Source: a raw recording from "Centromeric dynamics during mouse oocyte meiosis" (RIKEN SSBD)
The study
A collection of confocal time-lapses of mouse oocytes in meiosis, made to examine SUMO, PIAS ligases, Sgo2 and PP2A at centromeres, and centromeric cohesion.

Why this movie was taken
It is one of several recordings of oocytes expressing mNeonGreen-PIAS1-CENP-C; others express mNeonGreen-CENP-C, presumably as the control. The fusion was probably designed to bring the SUMO ligase PIAS1 to centromeres through CENP-C, but the record does not say so. Green is the fusion; magenta is H2B-mCherry (chromosomes). There is one fluorescence panel and no transmitted light. Each frame is a maximum projection of 10 planes 2.7 µm apart, so depth is lost and overlapping chromosomes merge. The field is 30 µm, at 0.068 µm per pixel. There are 41 frames about 20.1 min apart, from 0 to 802.2 min; time 0 is the first frame, and its meiotic stage is not recorded. Seventeen frames are missing and black. Images are smoothed (gamma 0.8) with fixed contrast per channel; bleaching is uncorrected, so dimming is ambiguous. Whole-field jumps are probably re-centring.
Question the movie was meant to answer (inferred): where is the PIAS1-CENP-C fusion over time, and how do the chromosomes of an oocyte expressing it behave during meiosis?

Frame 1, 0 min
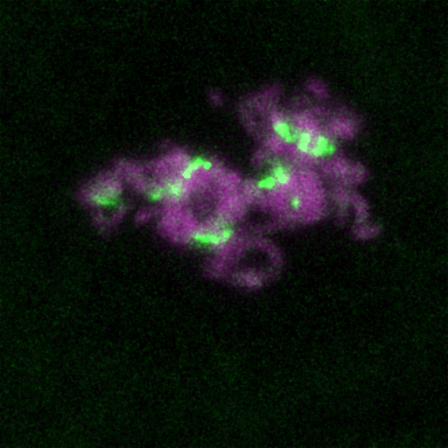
A mouse oocyte entering meiosis I carries 20 bivalents, each a pair of homologues held together by chiasmata and by cohesin along the arms. Every homologue has two sister centromeres near one end. CENP-C sits at the inner kinetochore, linking centromeric chromatin to the microtubule-binding proteins. At anaphase I, separase cuts arm cohesin, while Sgo2 with PP2A shields centromeric cohesin so that sisters stay paired until meiosis II. PIAS1 is a SUMO ligase, so fusing it to CENP-C probably tests what extra SUMOylation at centromeres does to kinetochores, chromosome behaviour or that protection.

The chromosomes now seem to be condensing but are not yet individual compact bivalents: H2B-mCherry shows a loose, irregular mass about 20 µm across, with thread-like arms at its edges and rings around chromatin-poor spaces. The fusion is concentrated on the chromatin, with little signal elsewhere, as expected if CENP-C directs it to centromeres. Far fewer than 40 separate foci are seen; they join into short rows, so centromeres are probably still clustered, as in prophase oocytes, although projection also merges them. No aligned plate is present. I would guess a time close to nuclear envelope breakdown, but neither envelope nor spindle is labelled.

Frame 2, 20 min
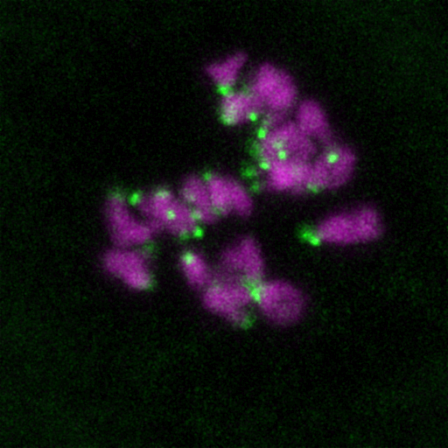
The oocyte's chromatin has resolved into separate, compact chromosomes, so the cell has very probably passed nuclear envelope breakdown and entered prometaphase I. In 20 min the threads and rings of H2B-mCherry have become smooth, short rods and blocks, probably bivalents, through Cdk1-driven condensation by condensins that reach chromatin after breakdown.

The centromere clusters have broken up too. PIAS1-CENP-C has gone from a few bright rows to roughly two dozen small foci, mostly at chromosome ends or edges, as expected for mouse centromeres near one chromosome end. This strengthens the view that the rows were clustered centromeres. Each focus is dimmer, at least partly because fewer overlap.

Many foci face inward: one isolated rod has its signal at its inner end and its arm pointing out. In normal mouse oocytes, a growing microtubule ball pushes arms outward while kinetochores stay close to it, so a similar process may be starting here. No plate has formed, and the bivalents are not visibly stretched between poles.

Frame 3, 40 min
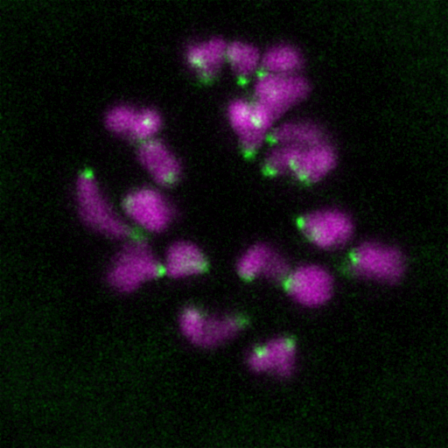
The oocyte's bivalents have moved apart and outward into a rough ring around a chromosome-free centre about 7 µm wide. The whole group has widened from about 19 to 22 µm, and some 17 bodies can now be told apart, which fits 20 bivalents with some overlap and argues against early loss of arm cohesion.

In normal mouse oocytes, microtubules growing in the middle push chromosome arms outward and form a "prometaphase belt", with kinetochores kept nearer the forming spindle. That probably explains this ring, perhaps viewed near the spindle axis, and strengthens the earlier guess. Many PIAS1-CENP-C foci still sit at inward-facing ends, so the fusion has not visibly blocked this early step.

Orientation is not uniform. A curved bivalent and a V-shaped one at the rim have foci near both ends, probably the two homologues' centromeres pointing apart. This could be early stretching, but lasting bipolar attachment cannot be judged from one frame.

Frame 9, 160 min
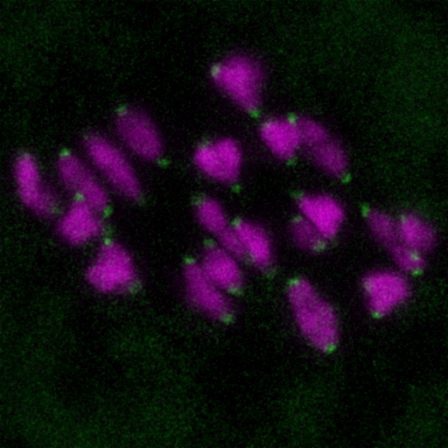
The oocyte's bivalents have turned so that most share one axis, with the two homologues' centromeres pointing in opposite directions. Bent or inward-facing before the two-hour gap, they are now mostly rods, diamonds or hearts with PIAS1-CENP-C foci at opposite ends. Some foci stand slightly off the chromatin. Spindle microtubules are probably pulling homologous kinetochores toward opposite poles while chiasmata and arm cohesin resist, stretching the bivalents. About 20 bodies can be distinguished, arguing against early homologue separation.

The ring has given way to a wide scatter, about 28 µm across, with bivalents also offset by many micrometres along their shared axis. Orientation has therefore outpaced alignment: this looks like prometaphase I with a bipolar spindle, not a metaphase plate. One frame cannot show whether attachments are stable, or whether the fusion changes the timing.

The foci are dimmer, while a faint haze is more noticeable outside the chromosome area. Some fusion may have left centromeres, but bleaching and depth could also explain the dimming.

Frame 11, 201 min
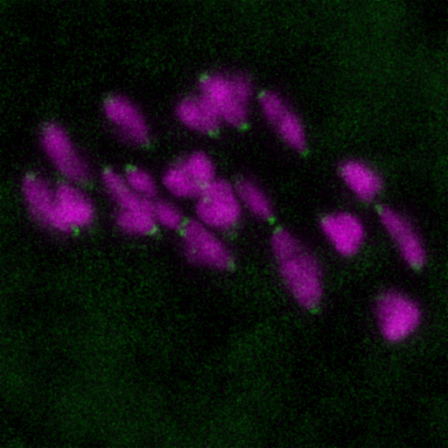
The oocyte is still in prometaphase I: its bivalents keep a common orientation but have not congressed to a spindle equator. Most rods still lie along nearly the same axis as at 160 min, several with PIAS1-CENP-C foci at both ends, so homologous kinetochores are probably still being pulled toward opposite poles. The group has narrowed into a band, from about 15 to 11 µm across, but that band runs oblique to the rods. Bivalent centres remain spread over some 20–24 µm along their own axis, no less than at 160 min, so this is regrouping, not a metaphase plate. In normal mouse oocytes alignment takes hours, so this alone does not show a delay.

In two places, foci of neighbouring bodies nearly touch. These are probably two bivalents lined up end to end, since homologues that had separated would have their centromeres facing apart. About 18 or 19 bodies can be told apart, again without sign of early homologue separation.

Several foci are fainter or undetectable; bleaching, depth or loss of fusion could explain this.

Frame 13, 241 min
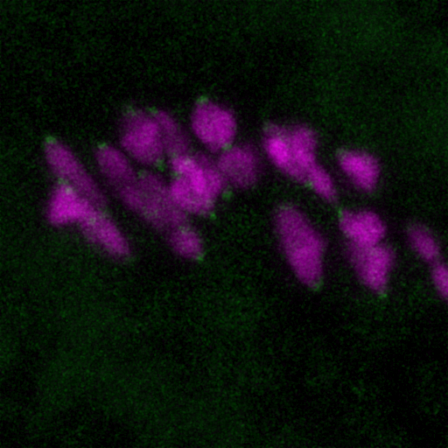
The oocyte remains in prometaphase I: its bivalents have changed neighbours but have not reached a common equator. Most still point along the same axis, several with PIAS1-CENP-C foci at opposite ends, so bipolar pulling on homologues probably persists. Yet they remain offset along that axis by nearly 20 µm, even with part of the group out of view, in an oblique, arched band. Kinetochore pulling and arm-directed motors probably keep shifting them individually; 40 min without clear alignment is not unusual in normal mouse oocytes.

Both pairs of foci that nearly touched at 201 min had already moved apart by 221 min, to about 1.6 and 2.6 µm, while the bodies slid past each other. This supports the idea that they were separate bivalents rather than one being pulled apart, although individual bodies cannot be followed securely to 241 min. About 16 bodies can now be distinguished, because several overlap on one side and the opposite end is cut off by the field, so the lower count is not evidence of loss. A rod there has two lobes joined at a narrow waist, perhaps homologues stretched around a chiasma, or two overlapping bivalents.

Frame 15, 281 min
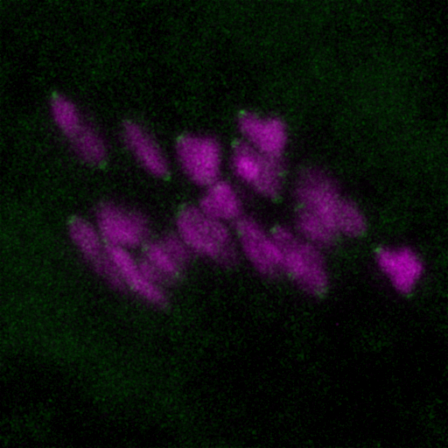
The oocyte is still in prometaphase I. Its bivalents are pulled along one common axis but have not gathered at an equator. Between 241 and 281 min the arched band has broken into a looser scatter, with rods keeping nearly the same orientation. Along that axis they still spread over about 20 µm, more than the roughly 15 µm across it, so individual movements are not adding up to congression.

Tension across homologues probably continues: one narrow rod carries PIAS1-CENP-C foci at both tips, about 6 µm apart, and a compact heart-shaped bivalent at one extreme has two opposed foci. Such paired foci argue that arm cohesion and chiasmata still hold. About 16 bodies can be distinguished despite overlap, with no separation into two sets.

In normal mouse oocytes most bivalents are usually nearer the equator by about four hours after envelope breakdown. If the early staging is right, this persistent spread hints at poor congression, but without a control I cannot attribute it to the fusion.

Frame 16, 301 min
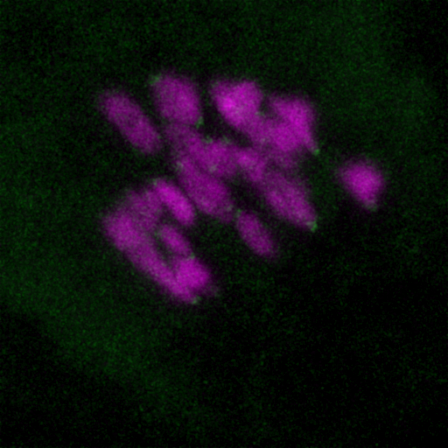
The oocyte's bivalents have drawn closer together along their shared axis, the first net movement that could represent congression. At 281 min the centres of the outermost bivalents lay about 20 µm apart along the axis; now they lie about 12 µm apart, while the group stays roughly 17 µm wide. Probably, antagonistic forces on kinetochores and arms are bringing outliers inward, although a tilt of the spindle could foreshorten the spread. They still overlap in several tiers, with one bivalent isolated on one side, so this is not a metaphase plate.

Tension on homologues probably persists: rods keep nearly the same orientation, and a compact bivalent carries PIAS1-CENP-C foci at opposite ends, about 4 µm apart. Two short rods lack a clear pair of foci, but weak signal prevents calling them separated homologues. About 17 bodies can be told apart. This weakens the hint of failed congression at 281 min; slow congression remains possible.

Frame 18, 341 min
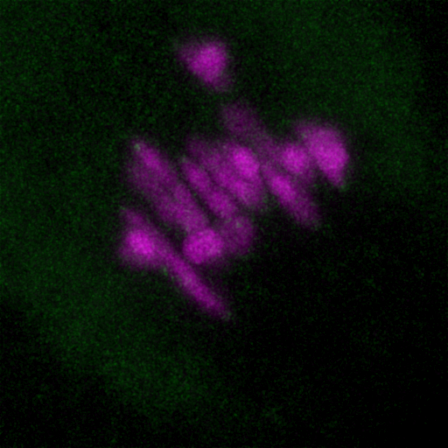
The oocyte's bivalents are now congressing: all but one have gathered into a rough metaphase-like band, with their long axes running across it. Leaving out that one bivalent, their centres spread about 12–13 µm along the shared axis at 321 min, in an oblique arch, and about 8 µm at 341 min, so much of the tightening came in the last 20 min. Balanced pulling on homologous kinetochores and arm-directed motors probably drive this, although spindle tilt could contribute. Slow congression now explains the earlier scatter better than failed congression.

The left-out bivalent lies about 8 µm off the band toward one presumed pole. Probably the same body carried opposed PIAS1-CENP-C foci about 4 µm apart at 321 min, so it appears bioriented but unaligned. On the opposite side of the band, the cytoplasmic fusion haze fades to near background within about 18 µm, while it stays strong on the bivalent's side. That half of the spindle may therefore already lie close to the cortex, ready for an asymmetric division. A slender rod about 8–9 µm long at the band's edge may be a stretched bivalent or two overlapping; there is no two-way separation of homologues.

Foci have become barely detectable since 321 min, perhaps through focus or depth, bleaching or real loss.

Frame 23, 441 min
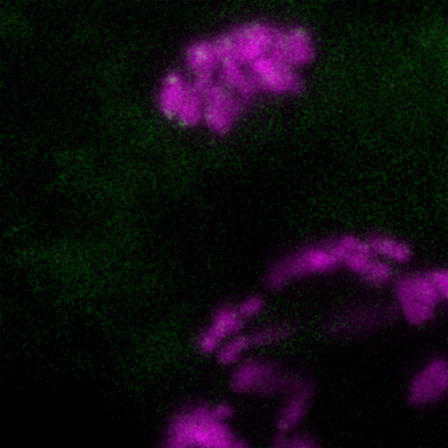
The oocyte has very probably gone through anaphase I: its single band of bivalents is now two chromosome groups, so separase has probably cut arm cohesin and let homologues part. At 361 min the band was intact, with one bivalent still about 8 µm off it. By 441 min a chromatin-free gap of about 9–10 µm separates the groups, roughly along the earlier axis of the rods. The 80-min gap hides the onset, and whether that bivalent aligned first.

The groups look unlike. One is a compact cluster about 11 µm long, surrounded by fusion haze. The other is a loose arc of rods and blurred masses, cut off by the field, with some slender bodies lying in parallel pairs. It lies on the side where the haze had already faded to background at 361 min, probably the cortical side, so it could be chromosomes spread in a forming polar body. Sisters coming apart too early through poor centromeric protection is the alternative. No membrane is marked, and chromatids cannot be counted.

PIAS1-CENP-C foci were clearer at 361 min and persist on the compact cluster, so their near-disappearance at 341 min was not complete loss. The loose group lacks clear foci, perhaps because of depth.

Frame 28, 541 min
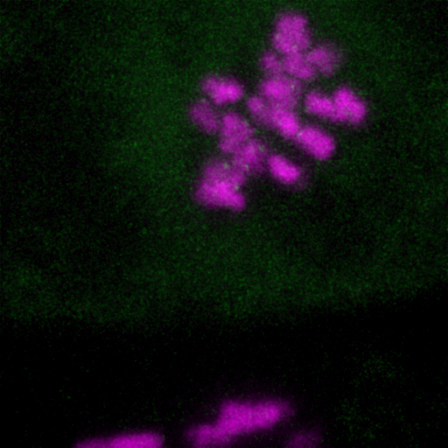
The oocyte has very probably completed its first division, and the egg set is now in a prometaphase II-like state. The diffuse fusion signal helps show this: already at 461 min its cytoplasmic haze fills the region around the egg chromosomes and ends at a smooth edge, with the other set beyond it in almost haze-free space, and the edge persists through 541 min. It is probably the egg's cortex and the other set probably lies in the first polar body, so cytokinesis was probably done within about 20 min of the 441 min view. This favours polar-body scatter over premature sister separation as the explanation for that set's loose arrangement.

The egg chromosomes loosened from one cluster into separate rods within the same 20 min and now spread about 14 µm without a plate. They stay condensed, as expected when Cdk1 activity returns without an interphase. About 16 bodies, some two-lobed, fit 20 overlapping sister pairs better than 40 separated chromatids. At 481 min one two-lobed body has a PIAS1-CENP-C focus near its waist, as sisters still joined at their centromeres would, but most foci are too weak to test cohesion. Meanwhile the polar-body chromosomes gathered from scattered bodies at 481 min into a few denser masses, partly out of view.

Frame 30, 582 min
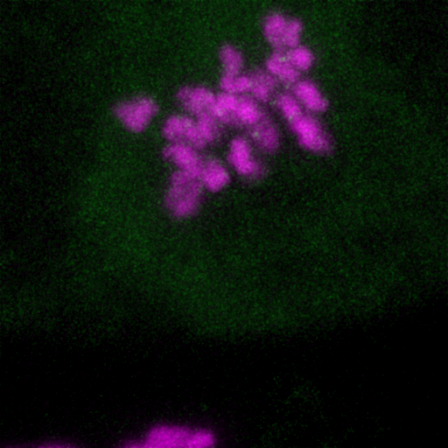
The egg chromosomes keep changing places without congressing, so the egg still looks like it is in prometaphase II rather than at metaphase II arrest. At 562 min they loosened, leaving wider gaps between rods across an area about 15 by 11 µm; by 582 min most had regrouped into an oblique band about 13 by 8 µm, hardly narrower than at 541 min. One body now lies about 5–6 µm off its midline. Several rods keep a similar tilt, roughly across the band, so a bipolar spindle may already be orienting them while motors and changing attachments shift them individually.

About 18–20 bodies can be distinguished, again without two-way separation, which favours sisters still paired. One elongated body has a faint PIAS1-CENP-C focus near its waist, and another region has two adjoining foci. Sister centromeres held together between splayed arms would look like this, but neighbouring chromosomes overlapping could too. The polar-body chromosomes remained compact masses, which partly left the field.

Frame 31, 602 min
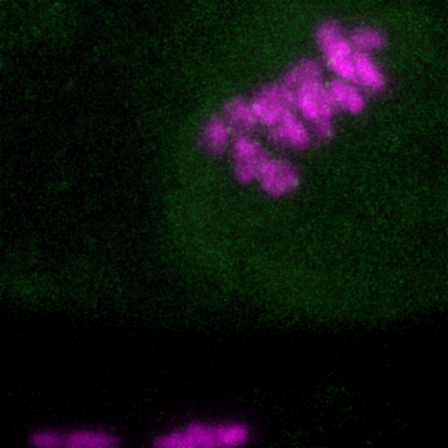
The egg chromosomes are now congressing: they have regrouped into a tighter, metaphase II-like band, although alignment is incomplete. From 582 to 602 min most of the band narrowed from about 8 to 5–6 µm, while its length stayed near 13–14 µm. The body that lay 6 µm off its midline is no longer separate; a small body at one end of the band may be it, drawn inward. Two bodies still bulge from one side.

Several rods keep their tilt and now lie almost square across the band, as expected if sister kinetochores are pulled toward opposite poles of a bipolar spindle. A turn of the spindle could contribute to the narrower view.

About 13–15 bodies are distinguishable, but overlap explains the lower count. No two-way separation is seen, so most sisters are probably still paired. A few faint PIAS1-CENP-C foci remain. One lies at the outer end of a bulging body, unlike the possible paired-centromere pattern at 582 min, so the foci still cannot settle cohesion.

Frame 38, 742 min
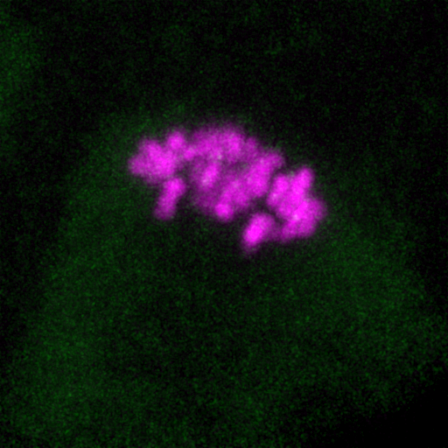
The egg chromosomes lost the alignment they had begun at 602 min and then largely regained it. At 662–682 min they had opened into a loose arc, roughly 14 by 10 µm, with several rods hanging separately to one side. By 742 min they form a band about 13–14 µm long, with most of it about 6 µm wide.

Rods kept a shared tilt even while scattered, and many now lie across the band. A bipolar spindle was therefore probably maintained while unstable or uneven kinetochore attachments let individual chromosomes slip off and return, though spindle turning could alter the apparent width. Two rods still protrude on the same side, so this approaches a metaphase II plate but is incomplete.

No two-way separation is seen, as expected if the egg holds at metaphase II awaiting fertilisation. Overlap and only a few faint PIAS1-CENP-C foci leave sister cohesion unproven. The polar-body chromosomes, again separate bodies at 662–682 min, are now out of view.

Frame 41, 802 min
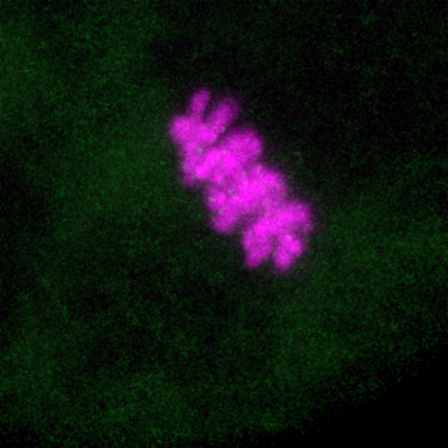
The egg's chromosomes have now come close to a metaphase II plate, in the last frame of the movie. The two rods that protruded at 742 min no longer stand apart, and the chromosomes form a fairly even band about 13 µm long and 6 µm wide, with many rods lying across it. Kinetochore pulling toward opposite poles has probably drawn the stragglers in. Two rods still splay at one end. The band has also turned by roughly 30°, so the spindle or the egg probably rotated; this makes apparent width an imperfect measure of alignment.

No separation into two sets is visible, which fits metaphase II arrest with most sisters still paired. About 14 bodies can be distinguished, and the few faint PIAS1-CENP-C foci, mostly inside the band or near one face, cannot prove cohesion. Overall, this oocyte expressing the fusion congressed slowly yet completed a first division; without the control, neither the delay nor the later unsteadiness can be assigned to PIAS1.

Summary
Bivalents attach, align and divide because pulling on kinetochores is resisted by chiasmata and arm cohesin, until separase probably cuts that cohesin. This oocyte probably began near nuclear envelope breakdown, with clustered centromeres (0 min). By 20 min it had compact bivalents, and by 40 min they surrounded a chromosome-free centre. By 160 min most pointed along one axis with homologous centromeres at opposite ends, yet they stayed spread over about 20 µm until 281 min. They drew together at 301 min and formed a rough metaphase-like band by 341 min, with one bivalent outside it, still unaligned at 361 min. Haze along one side of the spindle axis had faded by then, so that side probably lay near the cortex. By 441 min there were two chromosome groups, very probably anaphase I, and by 461 min a haze edge ran between them: one set probably lay in a polar body. The egg chromosomes stayed condensed, loosened, formed a partial band at 602 min, scattered by 662–682 min, and regrouped by 742 min. At 802 min they lay near a metaphase II-like plate with no second division visible. Spindle, cohesin and separase activity were not imaged.

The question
The movie answers the question partly. PIAS1-CENP-C is in clustered foci at 0 min, then in foci mostly at bivalent ends, as expected for centromeres. These fade steadily from 40 to 341 min and stay faint to 802 min, while cytoplasmic haze rises. Bivalents orient, align slowly, very probably separate, and re-form a near-plate (160, 301, 341, 441, 802 min), so the fusion did not block the first division. Two other fusion oocytes also divided, whereas three expressing CENP-C alone showed no division by 742–873 min. Starting stages differ, frames are missing and CENP-C excess may itself delay anaphase, so this is a lead, not proof of what PIAS1 does. No early homologue separation is evident; sister cohesion remains unproven without a SUMO readout or a second centromere marker.

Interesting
1. Bivalents shared an axis, many with opposed foci, about two hours before gathering (160–281, then 301–341 min). In normal mouse oocytes they first collect in a belt around the future equator and are then stretched [PMC12457643]. A same-day CENP-C oocyte already had a band at 241 min of its record; another fusion oocyte was also widely scattered before forming one. Early kinetochore pulling or weak arm-directed forces could explain this. The order is fairly certain, its cause is not. Test: label tubulin and kinetochores, add ligase-dead PIAS1, and assay cold-stable attachments.

2. Foci lost most of their contrast between 40 and 341 min, before division. In same-day CENP-C oocytes foci stayed strong for over 12 h, so general bleaching is an unlikely main cause; loss or poor retention of this fusion is more likely. Haze also rose in those controls, so it need not be fusion released from centromeres; new synthesis may suffice. Confidence is moderate. Test: FRAP, and endogenous CENP-C staining at matched stages.

3. The oocyte kept an unaligned bivalent at 361 min and had divided by 441 min; later, egg chromosomes gained, lost and regained alignment (602, 682, 742 min). A permissive spindle checkpoint, unstable attachments or weakened centromeric cohesion could contribute. Confidence is moderate for the movements, low for the cause. Test: image spindles at shorter intervals with a checkpoint marker, and measure sister kinetochore spacing in spreads.

